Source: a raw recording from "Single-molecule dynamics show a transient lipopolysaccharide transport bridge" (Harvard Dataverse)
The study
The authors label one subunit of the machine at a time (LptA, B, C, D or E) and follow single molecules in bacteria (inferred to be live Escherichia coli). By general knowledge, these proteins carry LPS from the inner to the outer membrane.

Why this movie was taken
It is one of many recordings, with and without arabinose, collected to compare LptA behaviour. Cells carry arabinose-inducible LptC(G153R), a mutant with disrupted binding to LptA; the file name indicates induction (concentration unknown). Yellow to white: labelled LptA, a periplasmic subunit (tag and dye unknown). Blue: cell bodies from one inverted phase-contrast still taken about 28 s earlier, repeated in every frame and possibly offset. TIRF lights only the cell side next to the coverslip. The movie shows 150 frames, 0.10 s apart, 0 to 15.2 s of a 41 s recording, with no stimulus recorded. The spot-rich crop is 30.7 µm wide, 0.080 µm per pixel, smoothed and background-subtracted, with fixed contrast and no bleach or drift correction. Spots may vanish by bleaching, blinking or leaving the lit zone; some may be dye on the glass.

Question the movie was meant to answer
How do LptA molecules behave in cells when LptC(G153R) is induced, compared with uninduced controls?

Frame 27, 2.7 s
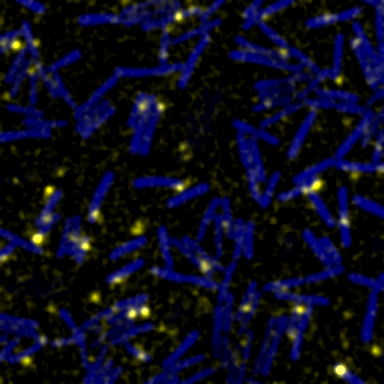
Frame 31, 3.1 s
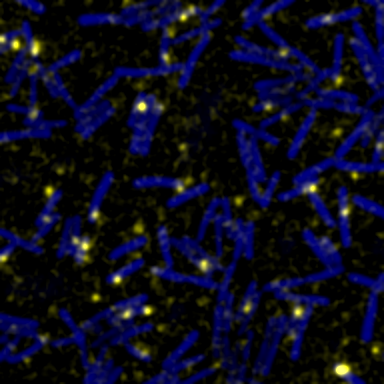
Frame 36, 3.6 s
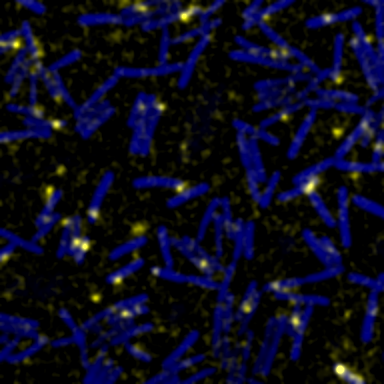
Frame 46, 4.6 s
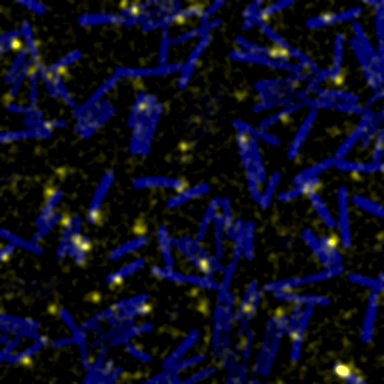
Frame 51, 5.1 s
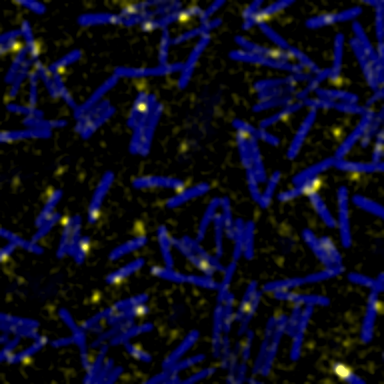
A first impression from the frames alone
A packed rod's end is occupied again at least four times. Seen in frames: LptA lights near this end at 2.6–3.1, 4.6–5.2, 7.8 and 9.9–10.8 s, within about 0.6 µm by eye, with dark gaps of roughly 1.5–2.5 s. The notes treat these as separate local events. Inference: this could be a favoured capture site that successive LptA molecules refill, or one blinking molecule that wanders within the pole. The positional spread exceeds the roughly 0.04 µm scatter of the isolated rod's held LptA, so one rigidly fixed blinker fits poorly.

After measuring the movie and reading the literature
Wandering LptA revisits one rod end
One end of a bacterium lights up at least four times in 11 seconds as moving LptA molecules pass through it; no capture site is needed to explain this, but whether each dark gap is a molecule leaving the lit zone or a dye switching off is not settled.

Two tests the claim needs could not be run: a proper comparison of dark times (only three main gaps here) and bleaching of this end alone. The rest of the 41 s recording was not available. The cause of the gaps is therefore untested.

The relighting is real. LptA is near the tip of the middle rod at 2.6-3.4, 4.5-5.5, 6.9-7.8 and 9.8-10.8 s, with gaps of 1.1, 1.5 and 2.0 s. A stricter grouping counts three visits instead of four. After correcting the phase offset, the spots lie along one rod.

In all four visits the signal moves 0.15-0.25 um per frame over 0.4-0.8 um, while four measurable fixed spots step 0.045-0.076 um. Two molecules are visible together in frames 26-33, and in two visits the spot leaves toward mid-rod. So neither a rigid blinker nor a pinning site fits. The reader's other option, a moving molecule that blinks, remains open.

The end is unusual in its field. It is the only one of 106 rod ends with at least four visits; 93 had none. Two other movies give 1 of 105 and 0 of 27. Among 38 ends with any visit, two had at least four. A model of free diffusion without a capture site gives 1.5-25%, so this is what the best of many ends could show by chance. Places revisited at least three times occur in all five other movies, induced and uninduced, but not all are rod ends.

Some measurements point the other way. Of 53 bright detections, 37 lie near the tip, about twice the model mean; 10-19% of model rods do this. The gaps are shorter than the general model medians, though close to those of model rods with four visits. Several visits end within one frame, and one fixed spot goes dark for 0.8 and 1.0 s, which favours some blinking.

Projection matters: TIRF and a flat image turn continuous movement round a rod into separate visits, and the short excerpt limits the count. Smoothing and static background subtraction would not create moving bright spots.

The best explanation is ordinary wandering of LptA through this end, with exits from the lit zone and perhaps blinking making the gaps. The nearest paper opened says mobile molecules in thin bacteria are lost briefly and reappear many times; only the LptA example is new. New LPS is reported absent from old poles of E. coli. The source paper could not be read.

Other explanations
(1) Moving molecules that also blink: about 30% as the main cause of the gaps. For: one-frame endings, and 1 of 5 brighter fixed spots had dark runs of 0.8 and 1.0 s. Against: 4 of those 5 had none of 0.8 s or more in the frames examined. Blinking and exit cannot be separated here. (2) Favoured polar capture site: about 6%. For: the 70% polar share and the rarity of such ends (1 of 106). Against: no pinning in 4 of 4 visits and ordinary steps (movie median 0.18 um). Loose attraction is not excluded. (3) One rigidly fixed blinker: about 1%; contradicted by the steps and by two spots at once. (4) Visits split between rods: a few per cent; disfavoured by corrected positions, but cells overlap at the inner end. (5) Drift, noise or display artefact: under 1%.

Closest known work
PMC11301680 (opened at passages) is nearest: in thin bacterial cells 'mobile molecules are lost only transiently and reappear multiple times', and TMR dye switches repeatedly between bright and dark. Same: mobile molecules in E. coli vanish and return. Differs: MutS, not TIRF exit; it puts losses mostly down to changes in spot brightness and shape. What is left as new is only an LptA example at one rod end. PMC11898776 (opened at passages): new LPS is not inserted at old poles of E. coli although LptD is there; it does not track LptA. PMC13742822 (opened, abstract only): LptC-LptH structure, no tracking. PMC10842706: source, not readable.

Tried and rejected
Drift, noise and saturation were checked. My earlier claim that several such rod ends are expected in view was tested and withdrawn: 1 of 106 ends. The 6 places with at least 4 visits in a check are not all ends, and the others were not inspected. Checks failed part-way (greyscale files; simulation) and were completed in checks. A full dark-time comparison is not possible with three gaps and few fixed spots; bleaching the end alone and the rest of the 41 s were not available.

